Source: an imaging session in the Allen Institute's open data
# A busy few, a quiet reserve and a moving eye: upper-layer neurons of visual cortex facing eight familiar pictures

Two neurons in this mouse's primary visual cortex looked almost useless. Each preferred the same photograph, and each answered only 3% of its appearances. But on the 13 occasions when that photograph appeared with the eye held about five degrees or more to one side, one cell fired 12 times and the other all 13. They seem to be dependable detectors of something that seldom landed on the right part of the retina.

They belong to a very quiet population. Through an hour of well-known pictures, seven of 108 cells produced two thirds of the detectable firing. Most of the others spoke rarely, and as a group did so more often when the eye left its usual position or a film replaced the pictures. Part of their silence probably reflects how narrow a range of retinal images the task supplies.

## The circuit and the experiment

The cells are excitatory neurons 175 micrometres deep, in layer 2/3, within a patch about 0.4 mm across. This layer is known to combine input relayed from the thalamus through layer 4 with local excitation, strong inhibition and feedback, and to send the result to higher visual areas. Each cell responds to a limited region of the retina, its receptive field.

The mouse, a 15-week-old female, was head-fixed on a running disc in the Allen Institute's change-detection task. A picture flashed for a quarter of a second every three quarters of a second, with grey between. Licking when it changed to another of the eight pictures earned water. Occasionally a flash was omitted. She had met these pictures in 17 earlier sessions. Five minutes of grey preceded the hour-long task, and five of grey and five of a repeating 30-second film followed it.

She ran during 83% of flashes, and her performance was modest. She caught 94 of 165 changes (57%), but also licked on 10 of 24 sham changes (42%) and cut short 72% of all trials by licking too early.

The cells carried the calcium indicator GCaMP6f and were imaged 31 times a second. A "transient" here is a brightening six times larger than the cell's noise, typically at least 20%. Such imaging misses most single spikes and spike pairs (Huang and colleagues, 2021), so transients are probably bursts, and "silent" means without detectable bursts. A trace of screen light reached the microscope about 15 ms after each logged picture onset, confirming the timing. It was far too weak to mimic a transient.

## A few cells carry the pictures

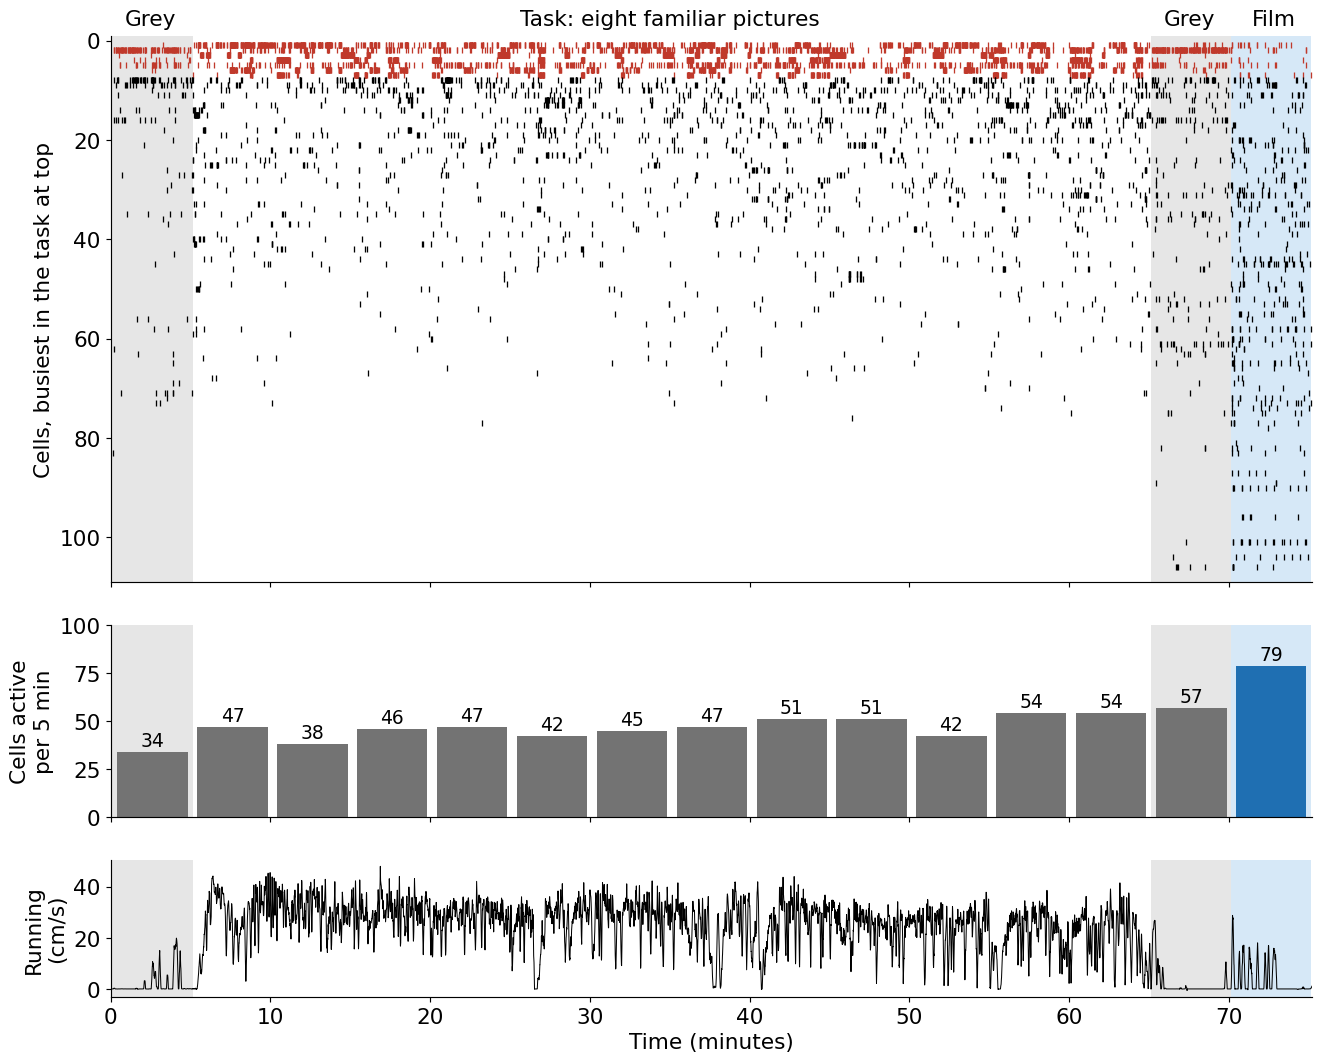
**1. The average flash evokes a transient in about one cell.** Each tick in the figure is a transient, with the seven busiest cells in red. Those seven produced 66% of the task's 5,630 transients. The median cell produced seven in the whole hour, and 31 cells produced none. A flash recruited 0.9 cells on average, and 44% of flashes recruited none.

The events were as unequal as the cells. The median transient was a 53% brightening, the largest exceeded 700%, and the top tenth supplied 42% of the summed amplitude. Large isolated transients fell by half in about 0.15 seconds.

About 40 cells favoured some pictures beyond chance, but only five answered their best picture on more than a quarter of its flashes. These five reliable cells responded 40% to 94% of the time. The most reliable answered each of the other seven pictures on fewer than 1% of flashes. Coverage was therefore patchy: three pictures evoked a response somewhere in the patch on 89–96% of flashes, the other five on 26–60%. Transients identified the picture on half of held-out flashes, against one in eight by chance, and the seven busiest cells alone reached 47%.

The mouse's choices did not follow this patch. She caught 57% of changes when no recorded cell responded, and 57% when at least one did. These cells are a tiny sample of those available to her.

Sparseness itself is expected. Yoshida and Ohki (2020) found that about 1.5% of cells respond to a given natural image in awake mice, and Garrett and colleagues (2020) found fewer responsive cells for familiar than for novel pictures in this task. The probable mechanism is a high effective threshold: inhibition allows a burst only when the input closely fits the cell's preference.

**2. A film spreads the same amount of activity over different cells.** The film evoked 499 transients, within the range of five-minute stretches of the task (374–549). Yet it involved 79 cells, compared with 38–54 for those stretches. The five reliable picture cells fell from a combined 44 transients a minute to six.

The 47 quietest cells had produced 46 transients between them in the entire task. They produced 29 in just five minutes of grey afterwards, so the task may also have held them down, and then 142 in the film. The film's content drove them: 96 of those 142 recurred within half a second of the same moment in another showing, where chance predicts 28. Running amplified this activity, but with the mouse still it remained about three times the rate in grey. In all, 26 of the 47 fired in the film, including 11 that never fired in the task.

Many quiet cells are thus visually driven neurons whose preferred input is probably missing from the eight pictures. The film moves, contains many more images, had not been repeated for the past hour and was watched by a mostly stationary mouse making wider eye movements. This session cannot say which of those differences mattered most.

## Where the eye points helps decide who fires

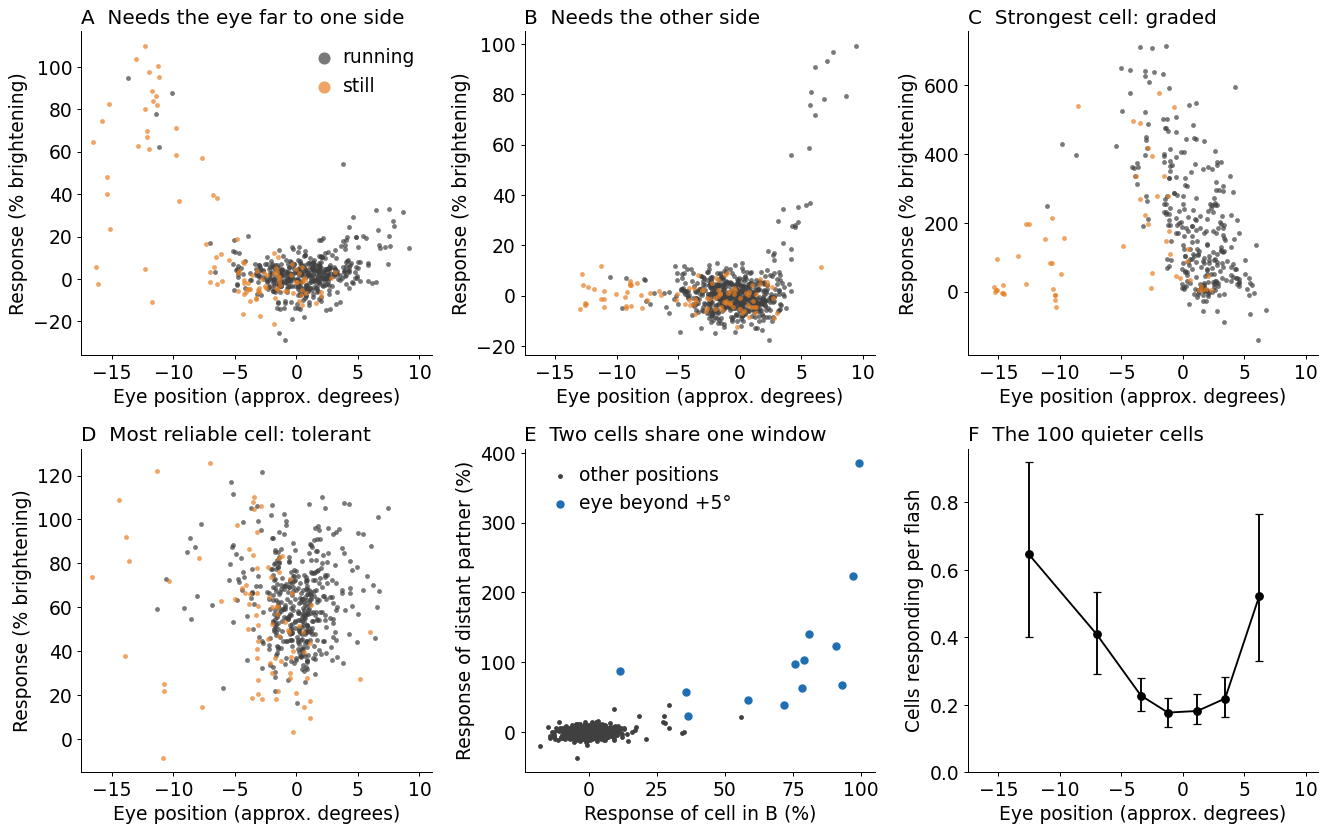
**3. Some apparently unreliable cells are reliable at the right eye position.** The eye made about 820 quick shifts during the task, typically of six degrees and mainly horizontal. It stayed within three degrees of its usual position on 72% of flashes. These angles assume a typical mouse eye and are approximate. In panels A to E, each dot is one flash of the cell's preferred picture, with the eye steady.

The two cells of the opening (B and E) lay 118 micrometres apart. Their 13 favourable flashes came from six separate episodes. Outside that window of eye position, drawn after seeing the responses, each responded to 8 of 665 flashes. A third cell (A), which preferred another picture, responded best with the eye turned the opposite way. It answered 28 of 32 flashes beyond about seven and a half degrees, and 18 of 526 elsewhere.

In these three cells, eye position predicted 41–69% of the variation in response size on held-out flashes. Running, pupil size, licking, brain movement, repetition and elapsed time together predicted 7% at most. Nor did the cells simply report the eye's angle. With the eye in their window but another picture on the screen, the pair responded to none of 102 flashes, and the third cell to three of 152.

Milder dependence was common. Among 25 picture-selective cells active enough to examine, eye position improved prediction beyond chance in 16, and by at least five percentage points in 11. The strongest cell in the patch (C) lost two thirds of its response across about five degrees. The most reliable cell (D) was a clear exception, responding much the same over some 20 degrees.

Eye position also made cells look coupled. The pair's flash-to-flash correlation was 0.71, and only 0.24 once eye position was allowed for. Two pairs of reliable cells showed smaller drops, from 0.52 to 0.30 and from 0.36 to 0.28.

The likely mechanism is geometric. Turning the eye slides the picture across the receptive field, and a threshold turns a somewhat better fit into a burst. The sensitive and tolerant cells recall the classical simple and complex cells, though receptive fields were not mapped here. The tolerant cell might instead be facing a uniform stretch of its picture.

**4. Away from the usual view, activity spreads to quieter cells.** The 100 quieter cells were least active at the eye's habitual position, and more active on both sides of it (F, with 95% intervals). Together they gave 0.18 responses per flash near the centre and 0.51 beyond five degrees. The increase was still 2.5-fold (95% interval 1.9–3.5) after allowing for picture, running, pupil, licking, brain movement, elapsed time and how recently the eye had moved. Without five of the most position-dependent cells it was 1.8-fold.

This was partly an exchange, as expected if the busy cells are those suited to the usual view. With the same allowances, the five reliable cells lost a quarter of their responses off centre, and the whole patch gained only 1.2-fold (1.0–1.4). The seven busiest cells' share fell from 77% to 53%. Off-centre flashes engaged 53 different cells, against about 34 for an equal number of central ones.

A recent shift mattered too. With the eye near the centre, the first flash after a shift drew 0.42 responses from the quieter cells, against 0.15 when the eye had stayed put. The whole patch doubled its response, from 0.7 to 1.5 cells, about as many as a real change of picture recruited.

Release from adaptation is a natural explanation, since a shifted picture falls on fresh inputs. When the flash following a shift was omitted, the quieter cells stayed near their usual level, apart from one that tends to fire in grey, though there were only 25 such cases. Eye movements are also known to send a non-visual signal to this cortex through the pulvinar nucleus of the thalamus (Miura and Scanziani, 2022), and they may mark brief arousal.

My guess for the quieter cells' lasting dip at the centre is that familiarity is partly tied to retinal position. Repeated viewing would have weakened responses to each picture where it usually falls, leaving a displaced copy slightly new. Testing that would require moving the pictures while the eye stays still.

**5. Running strengthens some cells and falsely appears to suppress another.** With eye position, licking, pupil size and brain movement allowed for, at least five of the 25 cells responded more during fast running, and none convincingly less. With the eye centred, one reliable cell went from a 6% brightening at rest to 36% while running. The most reliable cell went from 46% to 60%. The patch as a whole barely changed, with 1.2 cells active per flash cycle at rest and 1.1 while running.

Stopping also moved the eye. It lay more than five degrees to one particular side on 29% of stationary flashes, but on only 1% during fast running. The cell in panel A consequently responded to 26% of flashes at rest and 4% while running, as though running inhibited it. Inside its window, however, it fired on 24 of 28 stationary flashes and all four running ones. Outside, it fired on 3–4% in either state.

The real gains fit a known circuit in which running recruits VIP interneurons, which inhibit other inhibitory cells and so release excitatory ones. That circuit was not observed here. Rest in this mouse also mostly meant a short pause, often to lick, so these comparisons say little about a relaxed animal.

## Adaptation over seconds and over the hour

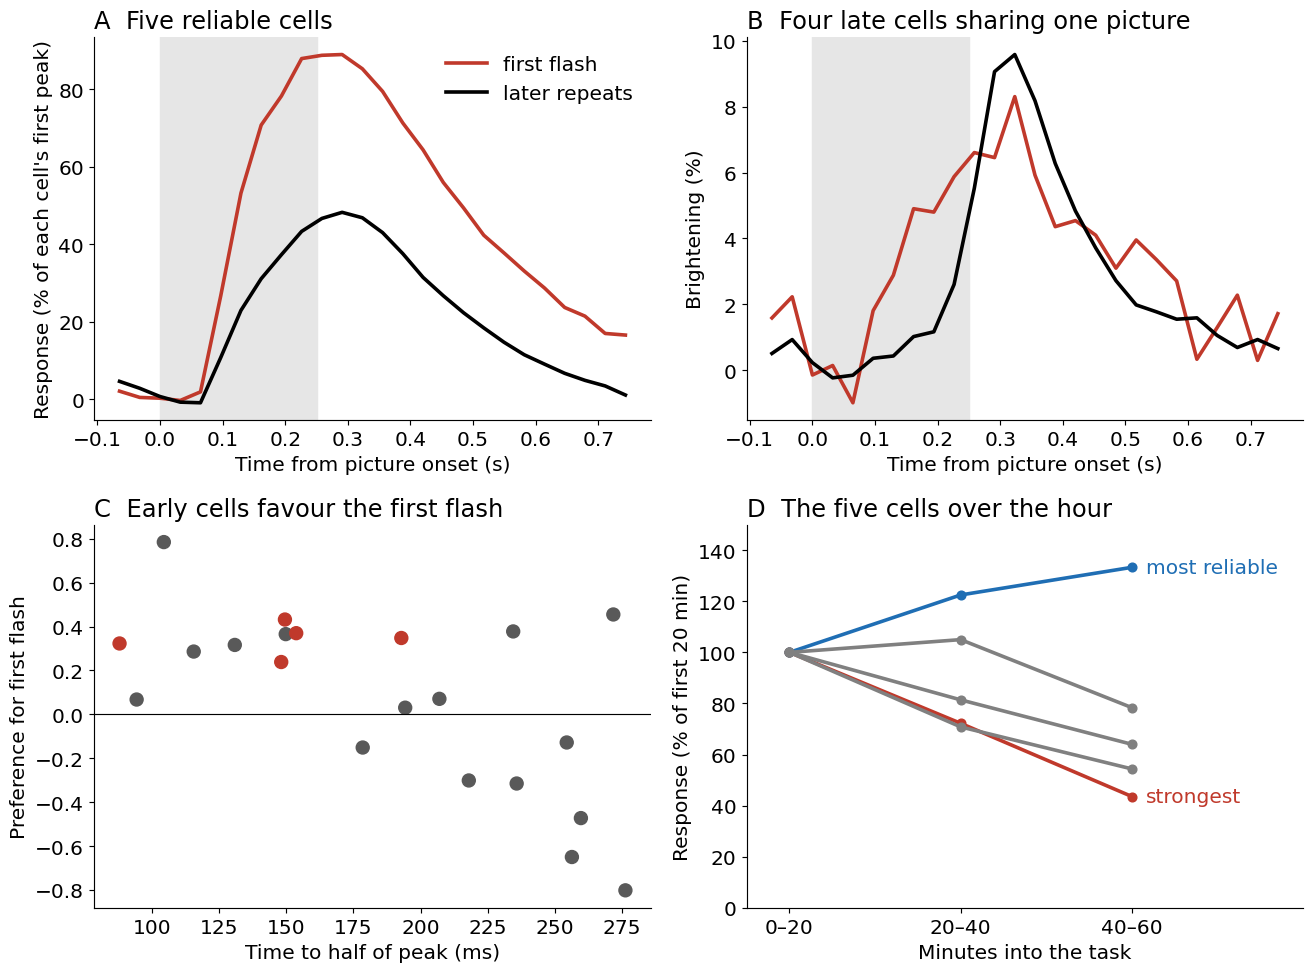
**6. Early responses adapt, while late ones show little sign of it.** All five reliable cells fired most on the first flash of their picture (A; shading marks the flash). From the fifth flash onward, with the mouse running, their responses were 40–72% of the first. The drop remained after allowing for eye position and speed, and in most of them a slower decline continued through long runs of repeats. Across the patch, a changed picture recruited 1.4 cells, against 0.85 for the repeat just before it.

Cells differed widely in timing, however. Among 21 cells with a clear response during or just after the flash, the time to half of the peak ranged from about 90 to 280 ms. Eleven of the 12 faster cells, those reaching it by 200 ms, preferred the first flash. Only three of the nine slower cells did (C, where positive values favour the first flash and red marks the reliable cells). The rank correlation between delay and first-flash preference was about −0.5, and weaker when fainter responses were included.

One picture was represented mainly by four late cells, 70–310 micrometres apart (B). They reached half of their peak at about 210–280 ms, around the time the picture vanished. That is too soon to be answering its disappearance, since even the fastest cell needed 90 ms. One of the four also had an early response, at about 100 ms, that largely disappeared with repetition. Their late response to repeats was 1.4 times that to the first flash, with an interval of 0.8–2.6, so growth is unproven. Late responses were small, and the mouse brakes at about this time after a change, which could itself reduce the first response.

Depression of incoming synapses is the probable cause of early adaptation. Models built on it reproduce neural responses and mouse errors in this task (Hu and colleagues, 2021). Late responses may depend more on recurrent excitation, or on fading inhibition. In this patch, the news that the picture has changed comes mainly from the early responses.

**7. Total activity holds steady while individual cells drift apart.** The three successive 20-minute periods contained 1,836, 1,922 and 1,870 transients. Beneath that constancy, the most reliable cell's response grew by about a third, while the other four reliable cells lost about 20–56% (D). The quieter cells gained about 30% in transients as eye shifts became twice as frequent.

Eye position explains little of the reliable cells' drift. Compared at matching eye positions, the four still lost 36–48% and the most reliable still gained 27%. Slow synaptic habituation could contribute, but the pupil also widened by 14% over the hour, so closely in step with time that plasticity and changing arousal cannot be separated. A uniform change in gain would not move cells in opposite directions, although a slight change of focus could. Their resting brightness changed by less than 6%, which argues against bleaching or a large loss of focus, but the imaged field did slide about 14 micrometres sideways.

## A cell that pictures switch off

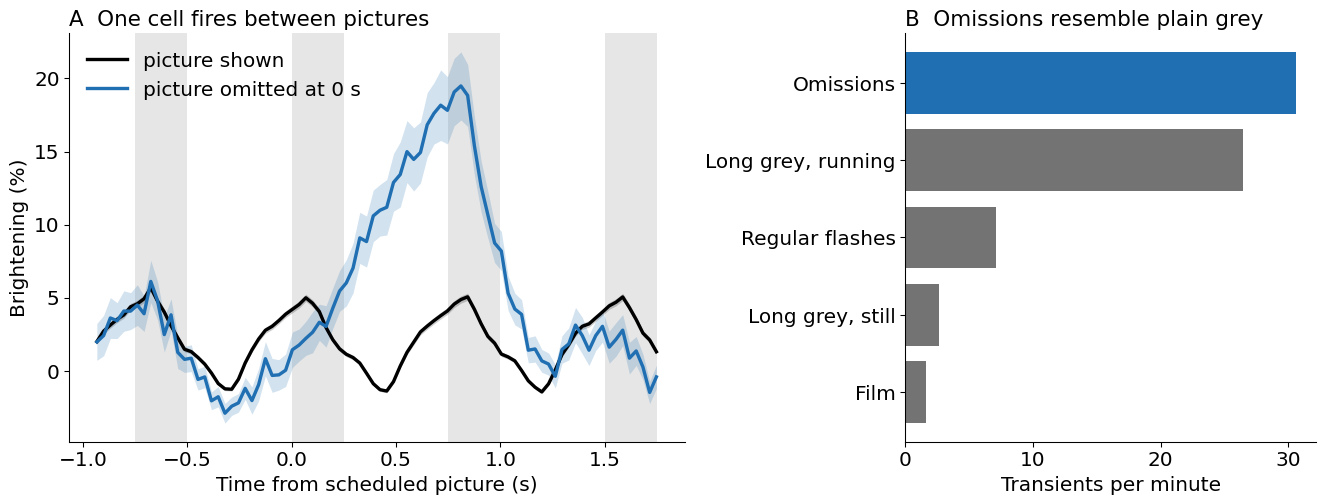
**8. The one clear omission response looks like release from suppression.** One of the seven busiest cells worked in reverse. All eight pictures silenced it within about 0.1 seconds, cutting its estimated firing by about 98% relative to the end of the grey gap. It resumed roughly a quarter of a second after each picture disappeared. When a flash was omitted, its signal kept climbing until the next picture arrived (A; shading marks scheduled flashes). It produced a transient on 37% of 137 omissions, against 9% of ordinary cycles. No other cell showed a comparable independent response.

This could pass for a signal of violated expectation, but the long grey periods suggest something simpler (B). There, with no flashes to expect, the cell fired 26 transients a minute while the mouse ran, close to its 31 a minute during omissions. That estimate rests on just 73 seconds, but the cell fired in all 13 running bouts. With the mouse still, it managed only 2.6 a minute. The film held it to 1.6 overall, and to about five even during running.

The cell seems to be excited by running and inhibited by visual pattern, so an omission simply gives it more time to recover. Electrical recordings in this task likewise show visual cortical firing ramping straight through omissions (Nitzan and Buzsáki, 2025). Such ramps are common in VIP interneurons and rare in excitatory cells (Garrett and colleagues, 2020). VIP cells are also active during running and suppressed by high contrast (Millman and colleagues, 2020). I would guess that this neuron is unusually dependent on the disinhibition they provide, although its excitatory identity rests only on the genetic label.

## What this patch shows

In this one mouse, familiar pictures were carried by a handful of dependable, adapting cells, backed by a much larger reserve that fired under narrower conditions. A film drew on that reserve, and so did a few degrees of eye rotation. Some of what looked like noise, coupling between cells and suppression by running followed from where the eye was pointing.

The individual cell types described here rest on few examples. A few of the 108 may be dendrites or duplicate outlines, and cells that never brighten are hard to find, so the true silent fraction is uncertain and probably larger. With no novel pictures in the session, it also remains open how much of the quiet was learned.

